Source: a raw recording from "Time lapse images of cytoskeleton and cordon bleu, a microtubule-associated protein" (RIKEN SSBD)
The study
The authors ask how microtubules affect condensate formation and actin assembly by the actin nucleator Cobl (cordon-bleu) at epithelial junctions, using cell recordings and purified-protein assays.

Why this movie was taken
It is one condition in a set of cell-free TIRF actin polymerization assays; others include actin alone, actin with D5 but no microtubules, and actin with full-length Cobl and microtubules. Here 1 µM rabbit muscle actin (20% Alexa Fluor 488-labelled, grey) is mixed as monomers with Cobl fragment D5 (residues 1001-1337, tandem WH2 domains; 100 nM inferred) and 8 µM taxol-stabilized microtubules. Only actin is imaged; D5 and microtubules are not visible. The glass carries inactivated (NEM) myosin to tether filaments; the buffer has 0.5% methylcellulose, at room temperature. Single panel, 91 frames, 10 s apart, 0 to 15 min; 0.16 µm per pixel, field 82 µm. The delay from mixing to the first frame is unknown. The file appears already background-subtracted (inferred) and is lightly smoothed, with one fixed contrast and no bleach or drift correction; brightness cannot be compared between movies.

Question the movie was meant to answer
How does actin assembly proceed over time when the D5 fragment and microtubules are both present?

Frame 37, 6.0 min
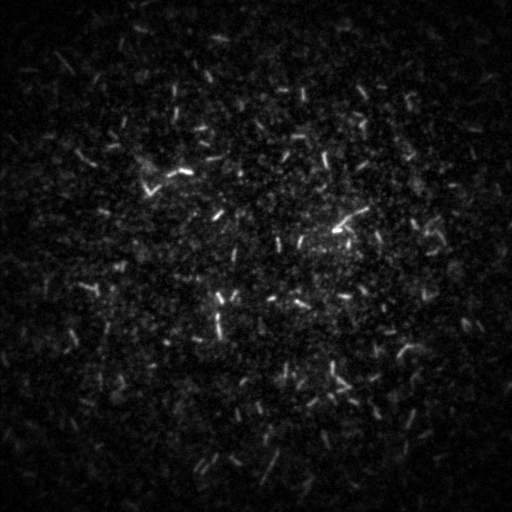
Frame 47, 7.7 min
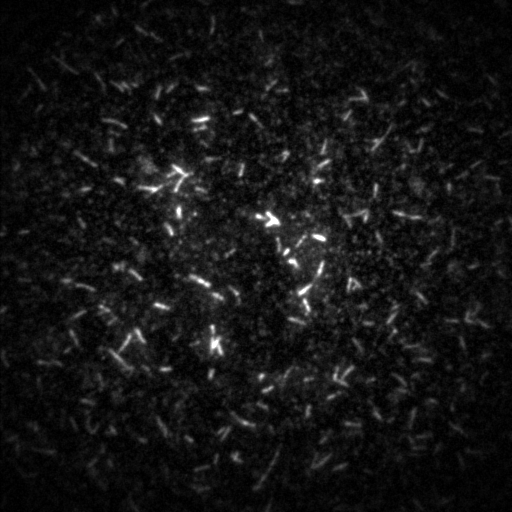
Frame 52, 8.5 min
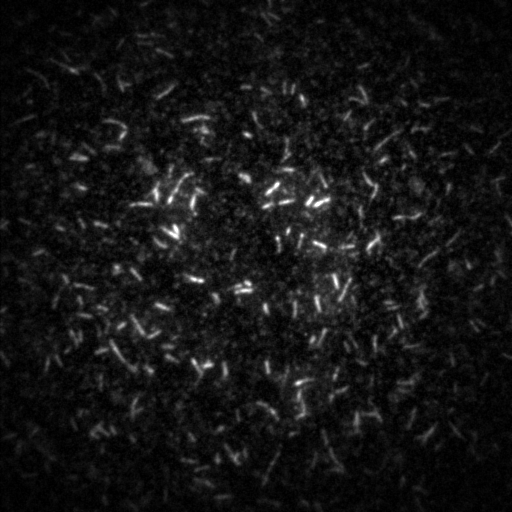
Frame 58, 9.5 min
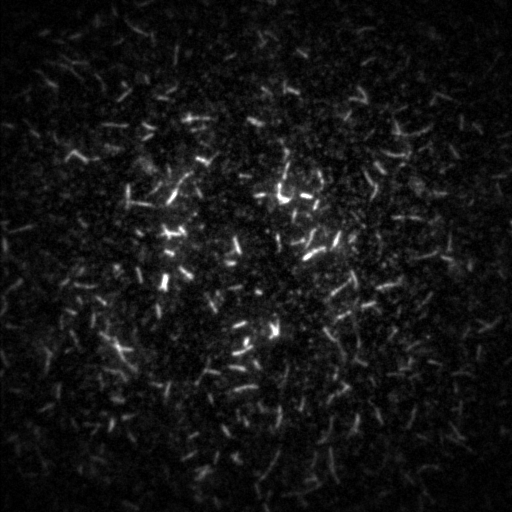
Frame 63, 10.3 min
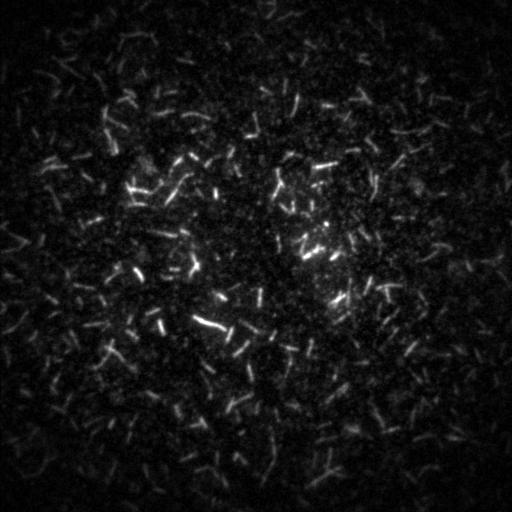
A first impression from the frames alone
Anchored filaments elongate several-fold too slowly, from one end, while total polymer keeps accumulating. Seen: the upright rod lengthens from about 1.8 to 3.4 µm over roughly six minutes, only at its upper end. The rod below the centre stays near 3 µm for minutes, and the lower-edge filament holds near 6 µm apart from contacts. Established: free barbed ends at 1 µM actin on inactivated myosin should add about 1.5 µm per minute. Continued accumulation to 15 min argues against full monomer exhaustion. Inference: D5 may occupy barbed ends or hold monomers in a slow-adding form, so it would be both nucleator and elongation brake. Alternatives are surface obstruction, slow labelled monomer, photodamage, or growth from the pointed end.

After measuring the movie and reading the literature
Slow filament growth also occurs in actin alone
Anchored actin filaments lengthen several times more slowly than textbook rates, but so do most tracked filaments in both recordings of actin alone, so slow growth is no evidence that the Cobl fragment is a brake; what slows them was not tested.

What could not be tested comes first: no movie has actin with microtubules and no Cobl, none varies D5, tether or light, and D5 with microtubules was filmed once. The cause of slow growth therefore stays open.

What is seen is narrower. The first reader noted that filaments held on the glass lengthen far more slowly than expected and proposed that D5 both starts filaments and brakes them. Two of the three named filaments behave as described: the upright rod grows from about 2.0 to 3.0 µm in five and a half minutes from its upper end, and the rod below the centre stays near 3 µm. The third does not: the lower-edge filament went from 2.4 to about 6.6 µm between frames 19 and 33, in jumps of 1.0-1.5 µm within 10 seconds at both ends. Monomers cannot add that fast at 1 µM; end joining or a settling tail is likely (inference). Over the field, 81 tracked rods have a median rate near zero, and none exceeds 1 µm/min.

The braking idea needs actin alone to be fast. It is not, in 2 of 2 controls: medians 0.23 (77 rods) and 0.15 µm/min (19 rods). D5 alone gives 0.15 (188 rods) and full-length Cobl with microtubules 0.18 (303 rods). About 661 of 668 rods in all five movies stay below 1 µm/min. Kymographs of one actin-alone movie and D5 alone show the same creeping or stopped ends. Bright artificial filaments growing at 1.5 µm/min were read as 1.46 and 1.44, although a quarter to a third of them were lost. A published assay at the same actin concentration and label fraction, with biotin tethers, reports about 2.2 µm/min.

Some measurements go the other way. Control 1 is significantly faster than the main movie; rods in actin alone end longer (3.5-4.0 µm against 2.6 µm); and brief spells above 1 µm/min are commoner in the controls (4.7-6.1% against 1.9%). More filaments sharing monomer may explain the lengths, but mild slowing is not excluded. The gap to D5 alone is marginal at the strict threshold (p=0.05), and there is none to control 2 (p=0.82). With one movie and dim rods this is a weak lead only.

Polymer keeps rising, from 12 to 478 µm detected length, because rods keep appearing; a review lists Cobl as nucleating and severing. I judge a shared assay property, such as tether obstruction, weak actin, photodamage or low free monomer, about 75% likely. Only the record of the source was readable.

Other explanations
(a) D5 itself causes the slow growth (barbed-end occupancy or slow monomer): about 7%. Against: D5 alone, 0.15 (CI 0.10-0.19), overlaps control 1 (0.08-0.27) and control 2 (-0.03 to 0.24); young rods 0.26 versus 0.23 and 0.16. For: shorter rods with D5.
(b) Further slowing from D5 + microtubules together, or microtubules in that sample: about 15% as biology. For: lowest movie; permissive threshold p=2e-5 versus control 1 and printed 0.0 versus D5 and full-length + microtubules; strict threshold p=0.015 versus control 1, 0.002 versus full-length. Against: p=0.07 and 0.82 versus control 2, 0.05 strict versus D5; young rods p=0.10 and 0.68 versus controls (0.008 versus D5, 0.001 versus full-length); one movie; rods are not independent replicates; only 27 rods at the strict threshold.
(c) Pointed-end growth: below 5%; polarity invisible, controls look alike.
(d) Local tether block or photodamage versus uniform monomer loss: part of the preferred class. Growing and stopped rods in one field favour something local; untested.
(e) Measurement artefact as main cause: unlikely, about 3-5%. The tracker passes the synthetic test, but loses 22-45% of inserted rods and any that wave or collide.

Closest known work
Nearest opened: PMC10216264 (passages). TIRF of 1 µM actin, 20% Alexa-labelled, biotin-tethered: 35.9 nm/s (about 2.2 µm/min), citing about 10 subunits/s elsewhere. Same concentration and label fraction; different tether, crowder and buffer; rates here are roughly tenfold lower, controls included. PMC4506460 (opened, passages): review stating Cobl WH2 domains nucleate, sever and let bound actin add to barbed ends, Spire caps weakly; this speaks against Cobl blocking barbed ends. Abstract only: PMC9674292 (VopF/L pointed-end elongation), PMC5753033 (WASP-family WH2 domains speed elongation), PMC4559358 (Cobl needs three WH2 domains to nucleate). Pausing from NEM-myosin or light is recalled, not checked: searches found no open paper. Left as new: nothing established; only the single-movie D5 + microtubule difference.

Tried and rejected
A first ridge segmentation counted speckle (over 1000 objects in control 1 before filaments were visible) and was discarded. A first synthetic test recovered too few rods and crashed; it was rebuilt with brighter rods kept within the field centre and a shorter minimum track, so it does not validate dim rods. Line profiles misread the lower-edge filament because internal speckle breaks the run; connected length was used, whose values at frames 23 and 34 (5.7, 9.0 µm) are contacts with passing rods.
Could processing make the result? Tracking uses a 3-frame temporal median, which removes moving filaments and smears steps, and kymographs take the maximum across a narrow band. Both apply equally to all movies, and synthetic rods passed through the same tracker; neither makes 1.5 µm/min look like 0.2. The archive's smoothing, background subtraction and 8-bit contrast cannot be tested; dim tips could be lost, which would shorten rods in any movie. Selecting rods stable enough to track favours slow ones. Saturation stays at or below about 0.2% and frames are not duplicated.

